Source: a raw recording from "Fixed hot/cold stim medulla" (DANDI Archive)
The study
The authors image live larval zebrafish while the water flowing past them is warmed and cooled, and ask how neurons of the medulla represent hot and cold. Optical planes were recorded one after another, each during its own run of the same sequence of about 18 min.

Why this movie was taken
It is one plane (index 15) of fish 73, 6 days post fertilisation, nac -/-; Elavl3-H2B:GCaMP6s, aimed at the medulla; neighbouring regions may be included. The indicator sits in neuronal nuclei and brightens with activity. One grey panel, 0-1068 s, 171 frames, each a 6.3 s average, so fast events are blurred; 0.893 µm pixels, smoothed, fixed contrast set for this movie alone, no motion or bleaching correction. Speckle is photon noise, focus may drift, and orientation may be rotated or mirrored. No structures are labelled. Approximate water temperature: 25 °C at start; cooling 40-84 s to 20.5; warming 84-110 s to 24, 141-164 s to 28 and 201-226 s to 32; cooling 314-427 s to 20.5; warming 506-555 s to 24 and 630-671 s to 30; cooling 764-823 s to 26 and 878-927 s to 20; warming 977-1017 s to 27; slight cooling 1030-1055 s, then warming to the end.

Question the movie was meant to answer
Does nuclear calcium fluorescence in this plane change with water temperature, and if so where and when?

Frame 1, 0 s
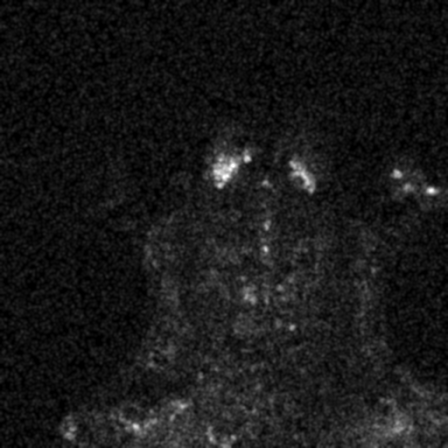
The hindbrain of this 6-day-old larva is resting in 25 °C water, about 40 s before the first cooling. In zebrafish, sensory neurons of the trigeminal ganglia and other skin-innervating ganglia detect water temperature and send it into the hindbrain. Earlier work there found cells that follow temperature level and others that follow its rate of change, feeding circuits that control swimming. The experiment asks whether medullary neurons separate hot from cold, and whether they report absolute temperature or its change.

Each neuron carries GCaMP6s on histone H2B, so firing-driven calcium brightens its nucleus, slowly and with a lag of seconds. Brightness in one frame mixes activity with expression level and depth, so only changes can reveal a response.

At baseline, two compact groups of nuclei on either side of the midline are brightest, the two unequal in shape, perhaps because the plane is tilted. A few bright cells line the midline, small paired groups lie farther along it, and a separate cluster sits well to one side, possibly in a peripheral ganglion. Most of the tissue between is dim, consistent with low nuclear calcium or weak expression. The paired groups may be tonically active or simply rich in indicator; the coming cooling should help distinguish these.

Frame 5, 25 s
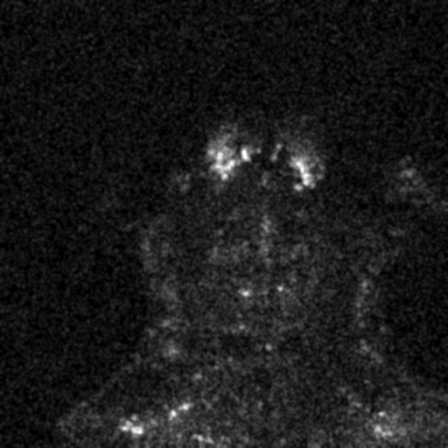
The water is still at 25 °C, so nothing here can be a response to the thermal stimulus. What changes most is probably which cells the plane cuts through. Over 25 s the lateral cluster loses its brightest nuclei, the distinct midline cells fade into a diffuse streak, and both paired groups gain nuclei around their edges, including small ones nearer the midline. The tissue outline and the clusters at the tissue's broad end are redrawn at the same time, and the tissue also slides sideways by roughly 1 µm. Such gradual, one-way change in unrelated structures fits a slow shift as the preparation settles, better than many populations changing their firing together.

Some real activity may be mixed in. Neurons excited when scanning began could be falling back to rest, since nuclear GCaMP6s decays over many seconds, and this might contribute to the lateral cluster's fading. The paired groups stay bright throughout, which still fits either tonic firing or rich expression. The first frame is therefore a poor baseline for the coming cooling.

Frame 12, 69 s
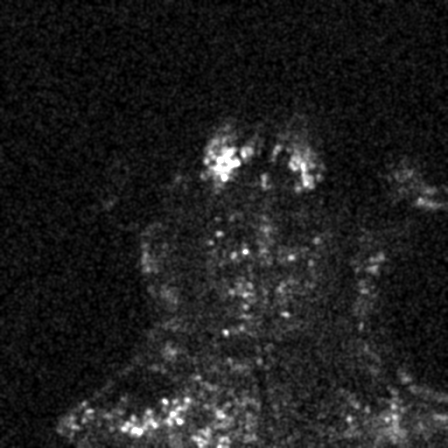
Neurons across the hindbrain are probably being recruited by the cooling. The water has been cooling for nearly 30 s, and scattered nuclei on both sides of the midline brighten in place from about 50 s. They become most numerous at 69 s, some forming loose transverse rows. At the broad end of the tissue, a dense population also lights up, much more strongly on one side. The paired groups brighten modestly, mainly the larger one, so part of their signal may be activity on top of rich expression.

The delayed, cumulative rise fits firing that builds calcium in the nucleus. Midline and tissue outline stay recognisable, so drift explains this less well than the earlier change, though the far-lateral cluster strengthens too and a depth shift could contribute to the asymmetry. Sensory drive and swimming or arousal triggered by cooling remain possible causes. The water is both colder and still cooling, so level and rate cannot be separated yet. The broad end is probably rostral, toward the cerebellum and midbrain, because in shallower planes of the same fish the opposite, narrow end runs into the spinal cord.

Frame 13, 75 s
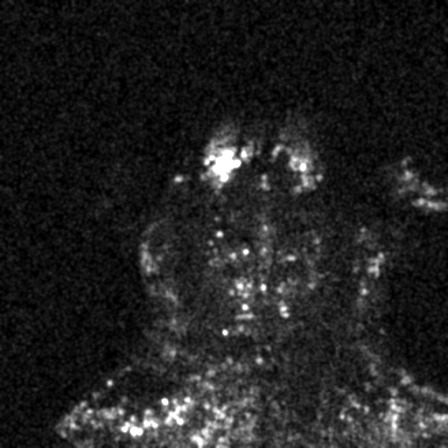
Hindbrain neurons near the midline stay active, and probably a few more join, as cooling passes 30 s. Several nuclei that lit up by 69 s keep their place and brightness, as expected if sustained firing holds nuclear calcium high, although slow GCaMP6s decay would also carry signal between frames. A midline nucleus, a small cluster beside it and a pair across the midline become brighter, while other nuclei barely change. Recruitment is therefore selective, and cells with different thresholds or delays could explain the staggered onset.

Not all of the change is neural. The tissue's lateral margins and the far-lateral cluster sharpen together, suggesting another small depth shift, perhaps from the fish moving. The larger paired group brightens further while part of the smaller one dims. That could be unequal activity, but a tilted plane shifting in depth would do the same, so it weakens the case for a cooling response there. Temperature is still falling, so level and rate remain inseparable.

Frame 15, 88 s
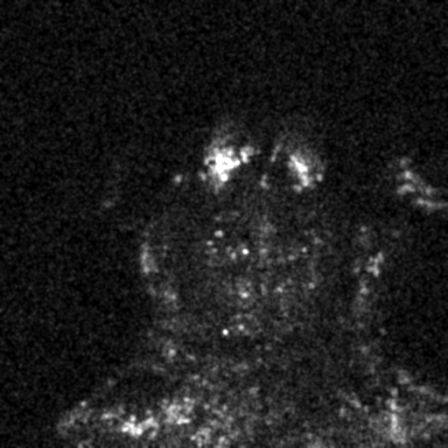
Many hindbrain neurons probably stop firing, or slow sharply, around the switch from cooling to warming at 84 s. Much of the near-midline cluster, the midline nucleus and the pair across from them dims by 82 s, and most are faint by 88 s. The water is still near its coldest, so this loss fits cells driven by falling temperature, or adapting cells, better than cells reporting cold level. The fall begins so close to the reversal that warming need not have caused it, and the end of a swimming or arousal episode would look similar.

Two nuclei near the midline stay bright and in place, so the loss is selective. However, the broad end also loses many sharp nuclei, and the paired groups change shape, with the smaller gaining a compact bright core. A slight depth shift probably contributes, since nuclear GCaMP6s usually fades gradually. The sustained firing suggested at 75 s now looks shorter-lived for most of these cells.

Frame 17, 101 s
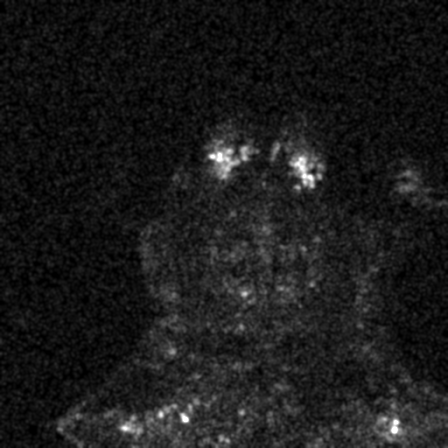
The remaining cooling-period signal is nearly gone as the water warms, but loss of firing is probably only part of the reason. The two brightest near-midline nuclei, which I had singled out as persisting at 88 s, are almost lost by 94 s, fast for nuclear GCaMP6s decay. The lateral margins and far-lateral cluster blur and fade with them, so the tissue is probably shifting in depth again. Because those margins sharpened during cooling, some of the apparent recruitment and its loss may reflect movement into and out of focus. One deeper-lying or steadily active midline nucleus dims but keeps its place.

At the broad end, most of the dense population fades while one nucleus on that side and a close pair on the other brighten stepwise to 101 s. These are candidates for neurons excited by warming, or released from inhibition by cold, though new cells entering focus would look alike. The larger paired group dims while the smaller shows more distinct nuclei, again fitting a tilted plane; later warmings can test whether the same nuclei return.

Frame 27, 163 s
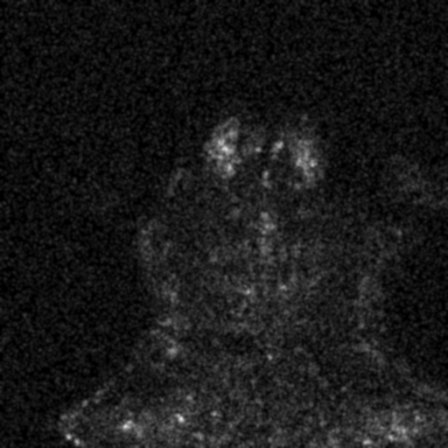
Warming to 28 °C, 22 s old, may be withdrawing drive from both paired groups. Their signal is level while the water holds near 24 °C to about 138 s, then falls by roughly a fifth in the larger group and a third in the smaller by 163 s, so the loss follows the ramp more closely than a steady drift or bleaching would. The near-midline nucleus that had stayed bright dims over the same seconds. Neurons suppressed by rising temperature, or that lose excitation from cool water, would behave this way. A plane displaced by heat is an alternative, since midline cells between and beyond the groups have become more distinct since about 113 s.

No neurons across the hindbrain are recruited in the way the cooling seemed to recruit them, at least in the cells still in this plane. At the broad end, the single warming candidate stays bright to 119 s and is lost by 132 s, as a neuron responding transiently to warming might. A nucleus at nearly the same place is bright again at 163 s, though slightly displaced, so it may be a neighbour. The opposite close pair faded soon after 101 s and has not clearly returned, weakening its candidacy.

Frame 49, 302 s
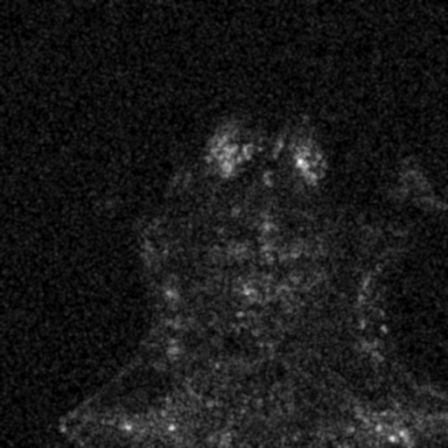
Warming to 32 °C is accompanied by one brief burst in the hindbrain, but sustained heat does not produce the broad recruitment that cooling seemed to cause. A nucleus beside the midline lights at 214 s, then a small cluster on that side at 220 s, near the end of the ramp; all are lost by 226 s. A momentary swim or arousal episode could do this, though the lateral margins brighten briefly too, so a jolt of the tissue is possible. One nucleus in the larger paired group then stands out at 226-232 s, and a similarly placed one at 258 s, as a transient heat response might.

The paired groups dim within about 10 s of the ramp's start at 201 s, by roughly a quarter to a third, as in the previous warming, then recover partly while the water stays near 31 °C. The near-midline nucleus falls almost to nothing by 226 s and is back by 245-258 s, still in full heat. Recovery at constant temperature argues against suppression by warm level; suppression by rising temperature, or a passing displacement, fits better. At the broad end, bright nuclei change position between moments, so the single warming candidate is not confirmed. Hot-responsive neurons may lie outside this plane.

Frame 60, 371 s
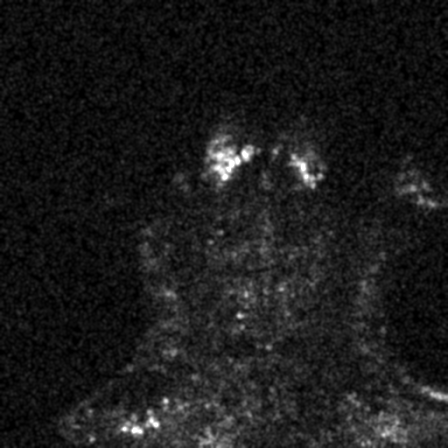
Renewed cooling is probably exciting the paired groups. The water began falling from 32 °C at 314 s; the larger group strengthens from about 320 s and has nearly doubled by 371 s, while the smaller rises less and peaks near 358 s. The larger group's rise begins before the far-lateral cluster starts to sharpen at about 339-345 s, so focus alone explains it less well. The water is still warm, which fits falling temperature or release from heat-driven inhibition better than a cold-level signal. On one side of the broad end, a cluster of nuclei lights up from 346 s and strengthens. The broad recruitment of the first cooling has not recurred so far.

Focus remains a serious alternative for the later part. The far-lateral cluster sharpens and midline cells near the paired groups fade by 371 s, as a depth shift would produce. Sharpening has now accompanied two coolings, so temperature itself may be moving the preparation or optics. A small near-midline nucleus also brightens in place, but it had been rising slowly since about 240 s in steady heat, so cooling did not start it; slow spontaneous activity or gradual drift fits better.

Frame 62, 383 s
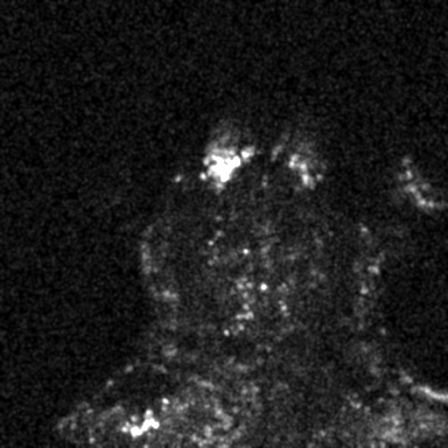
Hindbrain neurons near the midline are probably being recruited as cooling passes its first minute, partly repeating the first cooling. A column of nuclei on one side and a short row across from it emerge by 377 s and sharpen by 383 s, while a midline nucleus becomes bright only in the last frame. This resembles the midline nucleus, small cluster and opposite pair at 75 s, so some cells may be the same. If cooling is roughly linear, the water is now near 25 °C. A response to falling rate alone should have started sooner, so these neurons may need both falling temperature and sufficiently cool water.

The plane is shifting too: the lateral margins and far-lateral cluster sharpen, and the larger paired group brightens while the smaller dims, much as at 75 s. A return to the same depth could therefore reveal the same nuclei. The near-midline candidate from 371 s is weakened: its neighbours now change as well, while it brightens no further.

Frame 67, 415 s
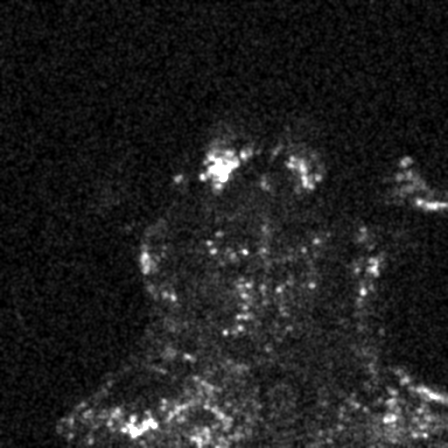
Cooling is probably keeping a selected set of hindbrain neurons active and adding others as the water approaches 22 °C, assuming a steady fall. The near-midline column dims at 396 s, then returns in the same places and is clearest at 408 s, suggesting renewed firing or a brief movement out of focus. Beyond it, a small lateral group gains a nucleus by 402 s, and two nuclei across the midline become distinct by 408-415 s, while much of the tissue between stays dim. Compared with the hot hold, over a quarter of the tissue is brighter and under 2% dimmer, more one-sided than swapping one layer of cells for another should be.

The midline nucleus from 383 s behaves differently: it falls to a quarter of its peak by 396 s, returns to about 70% of it at 408 s and fades again, more like two short bursts than sustained cold-level firing. The tissue's margin, far-lateral cluster and broad end also sharpen or change form, and the tissue has slid sideways by about 1 µm since 371 s, so movement still contributes. Both coolings run near 0.1 °C/s, yet recruitment appears mainly at about 25 °C or below, favouring a level component; the coming hold near 20.5 °C can test it.

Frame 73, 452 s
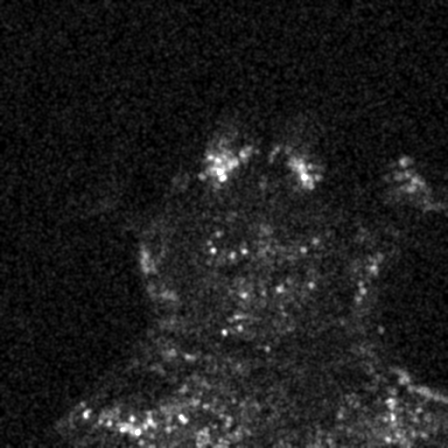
Some hindbrain neurons keep their signal after the main cooling stops, while others lose theirs. From 427 s the water only drifts slowly below 20.5 °C, yet the lateral row near the midline, including one nucleus that brightens by 440 s, and two nuclei across the midline are still distinct at 452 s. Slow nuclear GCaMP6s decay alone should have dimmed them over these 25 s, so continued firing at a cold level is plausible. One nucleus at the column's far end, dark throughout the heat, holds full brightness, which steady indicator content cannot explain. The near-midline column stays clear to about 440 s, then most of it fades by 446-452 s, leaving one main nucleus and a few at its far end. Neurons that adapt, or that need falling temperature, could fade this way.

Depth drift clouds this split: the lateral margin and far-lateral cluster's edge also fade, although the tissue's sideways position does not change, and separate bright nuclei appear at the broad end from 440 s. The larger paired group dims from about 421 s, before the hold, so cooling's end cannot have started that decline.

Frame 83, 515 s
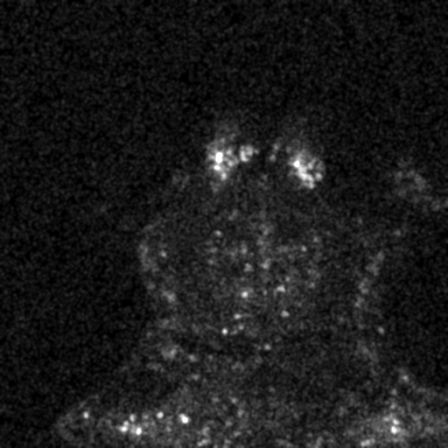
Most of the neurons that seemed to hold their signal in the cold are losing it before any warming begins, but not all. In the lateral row near the midline, one nucleus dims by 465 s, the other two stay distinct to about 471 s, and the row is faint by 484-496 s, while the water still drifts down from 20 toward 19.3 °C. This weakens my 452 s suggestion of sustained cold-level firing there; slow adaptation, or a need for faster cooling, fits better. One nucleus at the column's far end behaves differently, staying near full brightness to about 509 s. Because it was dark in the heat, it is the best candidate so far for a neuron that keeps firing at cold level. The column's main nucleus and one neighbour opposite also stay visible, the neighbour dimming by about half.

Focus still confounds this: the far-lateral cluster and tissue margins fade over the same period, while the smaller paired group shows more distinct nuclei. Yet the tissue keeps the same sideways position until about 500 s, and a nucleus bright among fading neighbours is hard to explain by depth alone. Warming began only at 506 s, so the single nucleus that stands out in the larger group at 515 s, and a few faint ones near the midline, are too recent to call warm responses.

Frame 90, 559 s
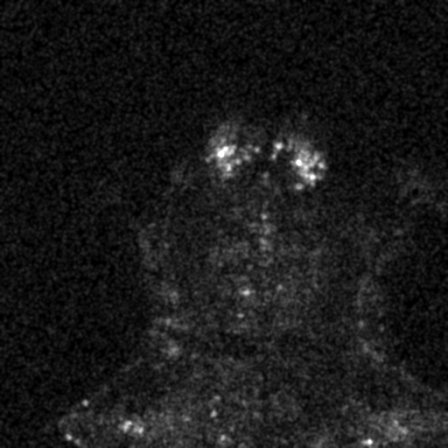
Warming from 20.5 to about 24 °C removes the remaining cold-period signal near the midline, and no lasting warm-excited population replaces it. The nucleus at the column's far end that held through the cold fades between 515 and 534 s, as withdrawal of cold-driven excitation would predict. Meanwhile a few nuclei that were dark in the cold, one on the midline and others to its sides, brighten at about 515-534 s and are mostly lost by 540 s. Neurons excited briefly as the water begins to warm could do this. So could a moving plane: the midline streak becomes clearer as the tissue margins and far-lateral cluster fade, and the tissue slides sideways over the same seconds.

The smaller paired group fills out with nuclei between 528 and 540 s, and cells on its midline side brighten from 547 s, while the larger group's medial cluster breaks up. The same opposition appeared in the first warming from cold, which suggests temperature-linked movement, though unequal activity remains possible. At the broad end, several bright nuclei disappear in the same step, too abruptly and widely for GCaMP6s decay alone.

The column's main nucleus survives into 24 °C but is roughly a third to a half dimmer than in the cold, so it is not independent of temperature; its neighbour opposite fades to a trace.

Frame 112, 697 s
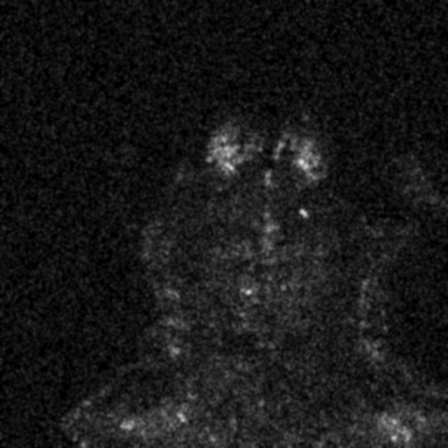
Warming to 30 °C may have excited one neuron near the paired groups, across the midline from the column's main nucleus. Its place is empty at 653-666 s, during the ramp, but it is bright by 672 s as warming ends, and still bright at 697 s in steady heat. Its neighbours barely change, so a general depth shift explains it poorly; sustained firing to warm level, or a short burst fading slowly, would fit. It stayed dark through the earlier rise to 32 °C, so spontaneous firing or a cell moving into the plane remains possible.

The rest of the hindbrain again shows no broad warm recruitment. Both paired groups fluctuate to about 622 s and then dim by a quarter to a third between 628 and 666 s, in step with the ramp, recovering only slightly by 697 s. The warmings to 28 and 32 °C did the same, so rising temperature may suppress these neurons, although a repeatable displacement remains possible.

The column's main nucleus halves during the ramp and returns by 691 s in steady heat, again like the earlier warmings. It therefore looks sensitive to rising temperature, or to movement that accompanies it, more than to warm level. Its neighbour opposite stands out at 672 s but is faint by 697 s.

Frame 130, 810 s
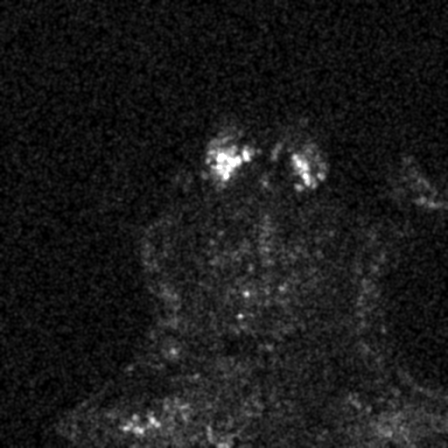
Cooling from a warm 30 °C is probably exciting the paired groups again, although a depth shift accompanies it. Cooling began at 764 s; the larger group brightens by about half between 760 and 810 s, and the smaller by about a third, most of it by 779 s, gaining a compact bright core. The water is still near 27 °C if the fall is steady. As at 320-371 s, a response this warm would reflect falling temperature or release from heat-driven inhibition better than cold level. A cluster at one side of the broad end lights up by 792 s too. But the far-lateral cluster sharpens and midline cells near the groups fade, so focus may create part of this.

The warm candidate stays visible through the 30 °C hold, dipping at 709 s and 728-735 s, is bright to 773 s, then declines over about 20 s and is lost by 792 s as the water cools through 28 °C. That favours sustained warm firing over a short burst, though the shift could hide it. Near the midline, the main nucleus sharpens. A second rises slowly from about 690 s in steady heat; it is the nucleus that climbed before and during the long cooling, so again cooling did not start it. Broad recruitment is absent, consistent with needing colder water.

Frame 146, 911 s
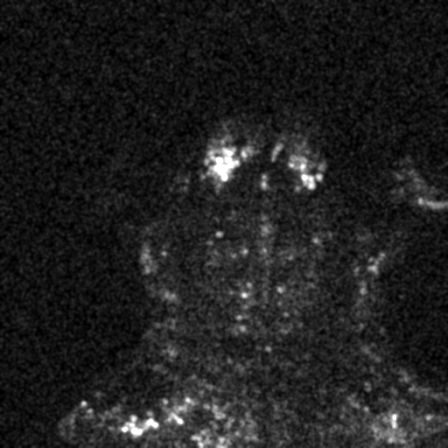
Cooling into the cold range is probably recruiting hindbrain neurons again. The water drifts from 26 to 24.5 °C by 878 s, then falls faster; column nuclei near the midline emerge by 892 s, and by 911 s, near 22 °C if the fall is steady, scattered nuclei on both sides stand out. This is the third such recruitment. The cooling from 30 to 26 °C ran at almost the same rate, about 0.085 °C/s, and recruited none, so cooling rate alone cannot be the trigger and cool water seems to be required.

The larger paired group dims as cooling slows near 26 °C and brightens again by 892-911 s, as drive from falling temperature would predict; the smaller group follows less strongly. The column's main and second nuclei persist throughout, and the main one strengthens somewhat, so richness of indicator is not the whole explanation.

The broad end strengthens sharply, but the margins and far-lateral cluster's edge sharpen too, so a depth shift contributes. Midline cells between the paired groups become clearer mainly from 892 s instead of fading as in the two previous coolings, so this shift is not an exact repeat. A small uniform rise in background at 892 s, outside the fish as well, adds slightly to every signal.

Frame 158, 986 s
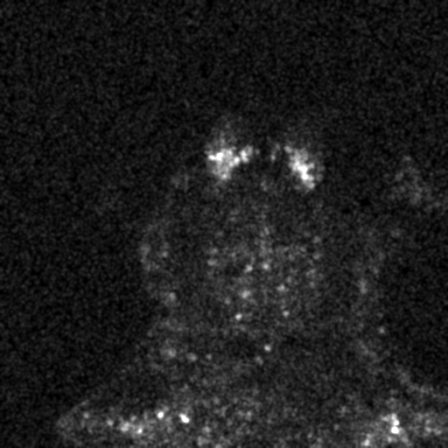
Cold-recruited hindbrain neurons reach their fullest recruitment around the end of cooling, then mostly lose their signal while the water still drifts down from 20 toward 19.3 °C. Nuclei on both sides of the midline strengthen by 924 s. One across from the column's far end is brightest at 930-936 s, fainter at 949 s and lost by 961 s, while a nucleus in the transverse row stays bright to 955 s and is faint by 974 s. A neighbour of the first peaks only at 942-949 s. These two were dark in the earlier coolings but flashed at 220 s during warming, so they may follow swimming or arousal more than cold itself. As in the second cold hold, the staggered loss before warming fits adaptation, or a need for faster cooling, better than steady cold-level firing.

Depth drift still contributes: the lateral margins fade from 961 s, and midline cells between the paired groups fade with them. The column's main nucleus lasts to 980 s but dims by 986 s, just after warming starts. Two other near-midline nuclei stand out at 986 s, the same two places that brightened as the previous cold hold ended. They may be neurons excited at the onset of warming, or cells the plane crosses on each return. The smaller paired group fills in as the larger loses bright nuclei, an opposition seen in both earlier warmings from cold.

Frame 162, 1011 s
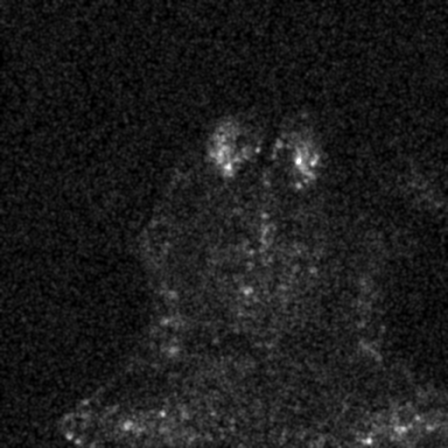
Hindbrain neurons near the midline are losing their remaining signal as the water warms from about 21 to 25 °C, and no broad warm-excited population replaces them. Several nuclei on both sides are still distinct at 993 s, but most are faint by 999 s. This is the third warming from cold to end this way, as withdrawal of cold-driven excitation would predict. Not all of them are leftovers from the cold: the two that stood out at 986 s last to 993 s and vanish with the rest, a brief appearance early in warming that repeats the previous rise from cold. Much of the loss comes in one 6 s step, together with the broad end's brightest nuclei, which is too abrupt for nuclear GCaMP6s decay alone. The far-lateral cluster fades while the midline streak sharpens, so a depth shift, perhaps linked to temperature, explains much of it.

Both paired groups now dim, so their opposite changes at 986 s did not last through the warming. A single nucleus in one group stands out as its neighbours fade, either still active or newly in focus. One near-midline nucleus, perhaps the column's main one, is at its lowest about 992-1005 s and partly returns by 1011 s while the water is still warming. It dipped in earlier warmings too, so it is probably not independent of temperature change or the movement that comes with it.

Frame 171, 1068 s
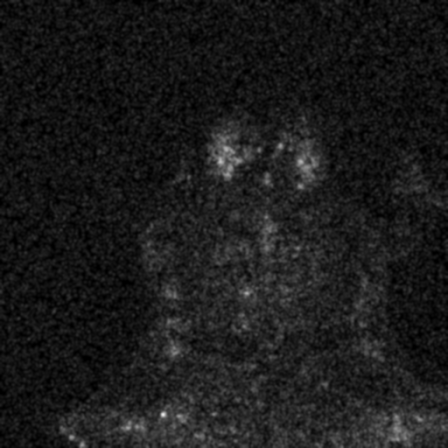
Slight cooling from about 27 °C may be weakly exciting the paired groups once more. As the water falls from 1030 s, nuclei in both groups and a short row on one group's midline side strengthen, peaking at 1049-1055 s. The broad recruitment near the midline does not recur, consistent with its apparent need for cool water. One midline nucleus had been strengthening since about 1011 s, during the warming, is brightest at 1036-1049 s and is half lost by 1055 s. It was also faintly bright in earlier warm periods and dark in the cold, so it could be warm-responsive, or a cell that the warm position of the plane brings into focus.

After warming resumes at 1055 s, both paired groups lose over a third of their signal by 1068 s, and the midline cells fade. A shared loss this fast is more like defocus than withdrawal of drive alone, since nuclear GCaMP6s decays slowly; yet the groups dimmed in each earlier warming above 24 °C, and one broad-end nucleus is sharp at the end.

Overall, this plane offers its best evidence for neurons driven by cooling into the cold range, most but not all of which fade during cold holds. Broad warm recruitment never appeared. Temperature-linked movement leaves even the cooling response provisional until motion is corrected.

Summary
In zebrafish, skin-innervating sensory neurons detect water temperature and relay it to hindbrain circuits that control swimming. Here, firing-driven calcium should brighten neuronal nuclei with a lag. Cooling into the cold range was accompanied three times by scattered nuclei brightening on both sides of the midline: 50-75 s, 377-415 s and 892-936 s. After the first cooling, the signal fell around the switch to warming (82-101 s). In both later cold holds most of these nuclei faded before warming (465-496 s, 949-974 s), as adapting neurons, or neurons needing faster cooling, would; one held from 383 to about 509 s. Cooling from 30 to 26 °C, at the same rate as the third cold step, did not recruit them, so they probably need cool water. The paired groups brightened earlier in cooling, from about 320 s and 764 s, while the water was still warm, and dimmed by a fifth to two fifths in each warming above 24 °C. Warming recruited no broad population, though a few nuclei flashed at 214-220 s and one neuron was bright from 672 to about 785 s. One near-midline nucleus was visible at most temperatures, strongest in the cold and dipping in several warmings. The plane also moved repeatedly with temperature.

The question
Partly. Nuclear fluorescence changes with temperature, most convincingly near the midline during cooling to about 25 °C and below (69-75, 383-415, 911-936 s). Around 415 s over a quarter of the tissue is brighter than in the hot hold and under 2% dimmer, more one-sided than exchanging one layer of cells for another should be; nuclei differ in timing, and another plane of the same fish brightened in the same three coolings. However, margins and line-like structures outside the nuclear groups brighten with nearly the same time course, and the tissue slides by up to about 4 µm in step with temperature, so movement contributes an unknown share. Cooling rate alone is an unlikely trigger, but cold level and adaptation are not fully separated, swimming was not recorded here, and warm responses remain unproven.

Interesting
1. The near-midline neurons may combine falling temperature with cool water, and then mostly adapt, with a few holding a cold-level signal. Three repeats make the response moderately likely. Motion-corrected volumetric imaging, with identical cooling steps from several starting temperatures and long holds, would test it; recording tail movement would separate sensory from motor activity.

2. The paired groups may follow the direction of temperature change, rising in cooling and falling in warming even above 24 °C, with partial recovery in some holds. This could reflect rate-sensitive drive or heat-driven inhibition. My confidence is low to moderate, because the groups also change shape with depth. A temperature-insensitive second-colour nuclear marker would correct for focus, and registration to a brain atlas would identify the groups; their place toward the caudal end beside the midline makes the inferior olives one guess.

3. The single neuron bright through the 30 °C hold, amid little-changed neighbours (697 s), may signal sustained warmth. It faded over about 20 s as cooling began, but my confidence is low: it appeared in one warming and stayed dark at 32 °C. Repeated 30 °C steps with depth tracking, followed by silencing it if it responds reliably, would test its role.

